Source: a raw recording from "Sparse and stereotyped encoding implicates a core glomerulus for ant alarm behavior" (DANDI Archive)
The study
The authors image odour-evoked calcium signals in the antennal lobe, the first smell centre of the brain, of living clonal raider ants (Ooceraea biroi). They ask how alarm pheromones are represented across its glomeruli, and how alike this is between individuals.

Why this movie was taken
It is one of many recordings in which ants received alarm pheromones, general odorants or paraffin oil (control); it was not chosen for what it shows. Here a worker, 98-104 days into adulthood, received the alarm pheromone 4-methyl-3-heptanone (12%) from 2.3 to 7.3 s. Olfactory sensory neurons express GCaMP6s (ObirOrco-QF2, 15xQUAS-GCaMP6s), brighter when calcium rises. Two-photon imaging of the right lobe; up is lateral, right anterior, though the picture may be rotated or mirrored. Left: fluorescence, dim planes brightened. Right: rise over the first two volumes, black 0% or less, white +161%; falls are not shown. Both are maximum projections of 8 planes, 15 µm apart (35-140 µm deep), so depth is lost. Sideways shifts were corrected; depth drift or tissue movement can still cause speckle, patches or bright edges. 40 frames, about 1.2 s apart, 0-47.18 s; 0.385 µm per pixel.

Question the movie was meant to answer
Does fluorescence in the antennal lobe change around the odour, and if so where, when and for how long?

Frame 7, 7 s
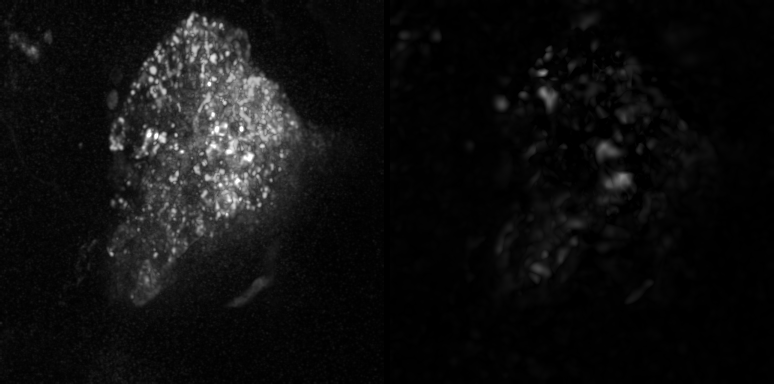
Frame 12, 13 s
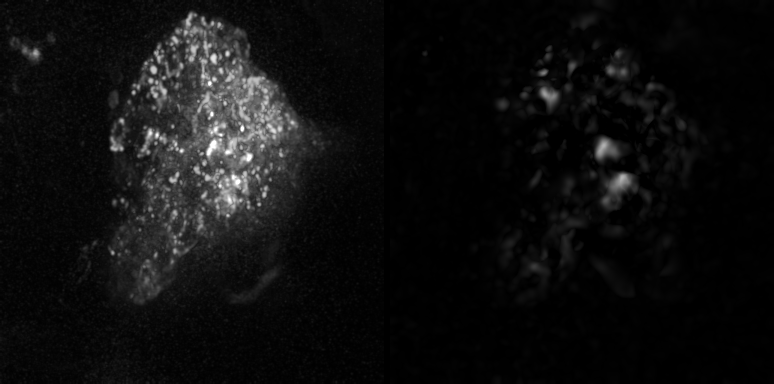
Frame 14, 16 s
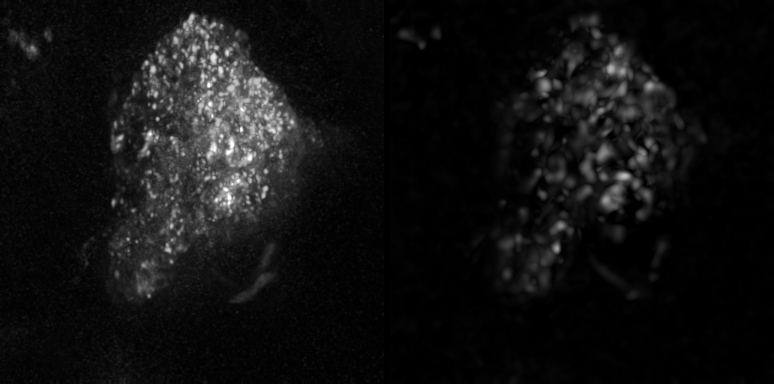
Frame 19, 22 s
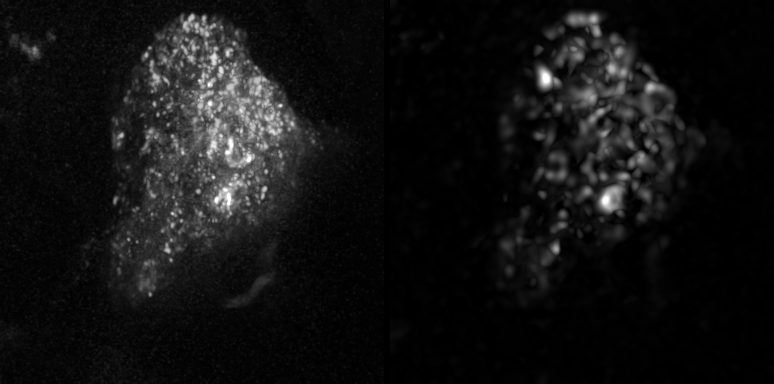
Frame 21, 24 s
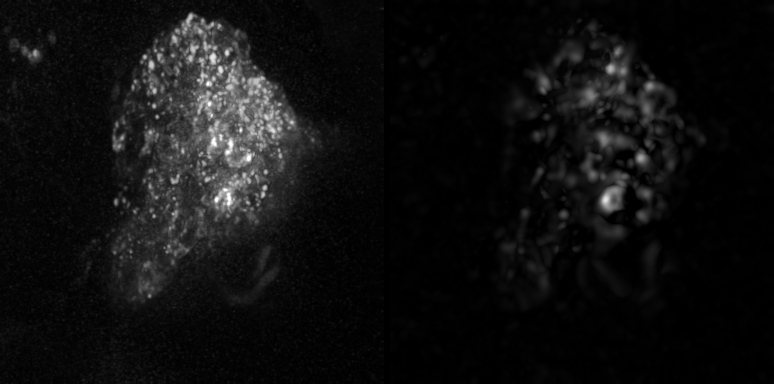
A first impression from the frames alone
The last volume acts as a near position-matched control, and the pair's large rise is not reproduced. At 47 s the lobe swings back to a state that looks like 7-13 s: most of the map is quiet, coarse puncta return, and a rounded body seems to reappear beside the lateral flank. If the pair's rise at 8-13 s came only from that tissue position, both territories should light up again. Instead the medial one is almost absent and its partner shows only a faint triangular rise. This comparison within one trial argues for real, odour-timed calcium in the receptor terminals, although motion coincided with the onset. That the two depths match is my inference.

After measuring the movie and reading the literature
Last frame controls only one alarm-odour spot
In one recording of an ant smelling alarm pheromone, the last picture is only a rough match to the tissue position at the response; against it one of two bright spots clearly stands out, while the other is only slightly brighter, so part of that spot's brightening may be tissue movement.

Depth could not be measured: the raw planes are already projected, so the 3D registration this claim needs was not possible. The available test came out against the first reader for one of two territories.

This ant's antennal lobe moves while it smells the alarm pheromone, so a bright glomerulus could be calcium or another depth entering the sampled planes. The first reader proposed that the last volume, at 47 s, returns to the tissue position of 7-13 s and acts as a control. In the rise panel neither central territory fully relights there: 19% lateral and 11% medial, against 37-56% and 57-68% at the response.

The lobe does jump at 47 s; that step is the poorest match of 39 in the movie, and 0 of 5 other movies end with such a jump. But the position match is loose. Volume 40 resembles volume 5 most (0.85); response volumes 7-12 rank 7th to 23rd. It is the best match to the response in 1 of 5 lobe regions; around the pair, pre-odour volume 2 is better (0.89 against 0.77).

Raw fluorescence separates the territories. The medial one is 47% brighter during the response than at 47 s and 31% brighter than before odour, beyond about 98% of sites. All 5 response volumes exceed all 26 control volumes. It stays raised (+30%) at 17-18 s, when the lobe is near the state of volumes 5 and 40.

The lateral one is only 9% brighter than at 47 s, within the spread of ordinary sites, steps up 38% from volume 39 to 40, and regains much of its puncta pattern. Its landmark-regression residual is 0.00, 0.16 or 0.31 depending on the model. Still, it too exceeds all 26 controls, and saturation slightly hides its excess. Movement and calcium both probably contribute.

In this ant's other trial with the same odour, roughly the same places rise 42-64% and 35-59% over each of four control volumes; with 0.75% 6-methyl-5-hepten-2-one they change by -13 to +9%. The repeat also moves, and its best controls match only at 0.65-0.70, so it supports but does not settle the cause. All this is one ant.

Maximum projection of planes 15 um apart could itself create the lateral return and part of either rise. Calcium, rather than depth, is inferred.

The biology is ordinary here: the follow-up paper reports sparse responses to this odour, peak frames 9-14 and exclusion of some trials for motion. The source paper could not be opened. What remains is a caution about one control.

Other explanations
1) Depth motion alone. Medial about 10%: against it, every control above. Lateral about 20%: for it, the f40 return and zero residual at K=3; against it, 0 of 26 controls reach the response, and the second trial. That trial moves too: f6-7, f7-8 correlation 0.78 and 0.48, and its best-matched controls match the response only at 0.70 and 0.65, so it does not exclude motion independently.
2) f40 is a true position match and both rises are clean calcium (first reader): about 10%; against it, matching ranks and the lateral fluorescence returning at f40.
3) Lateral signal at f40 is solely residual calcium: about 15%; against it, the +38% one-volume jump coincides with the position step.
4) Bleaching, saturation or scaling: about 3%. Lobe mean falls about 74 to 69. Up to 10% of lateral disc pixels saturate at f12 (0% at f40), so the lateral excess over f40 is somewhat underestimated.
5) Projection: the 8-plane, 15 um-spaced maximum could swap in a different bright layer with a small depth change; this can produce the lateral f40 return and part of either rise.

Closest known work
PMC11265976 (opened by passages; nearest): same group, species, volumetric approach and odour. Sparse OSN calcium responses to 4-methyl-3-heptanone (medians 4 versus 2 responding regions), baseline frames 1-5 because responses typically begin later, peak frames 9-14, a few trials excluded for motion artefacts. Differs: other ages and concentrations (3% and 48%); no late-volume position control in the passages read. Left as new: only the frame-by-frame audit of one trial's motion control, a technical caution.
PMC7318612 (opened by passages): z-motion correction in mouse cortex with an anatomical channel and reference volume; same problem, marker lacking here.
PMC5960692 (opened by passages): calcium outlasting the odour in Drosophila receptor axons; similar persistence, other insect.
PMC10334690 (source): attempted, not available.

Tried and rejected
Landmark regression: f7-12 form their own position block, so it extrapolates. With 3-4 components some unrelated sites show larger residuals than the pair (0.49; up to 2.55 at K=4), so it is weak support only. Cross-trial position matching: correlations only about 0.5 or less, so no cross-trial control, and the mapped place of the pair is approximate. Small xy realignment (up to 2 px) did not change which volumes match. In the low-dose trial the discs' rise panel reached 8-18% at f8-12 and crept to 26-28% late without an odour-timed step. PMC10334690 could not be opened.

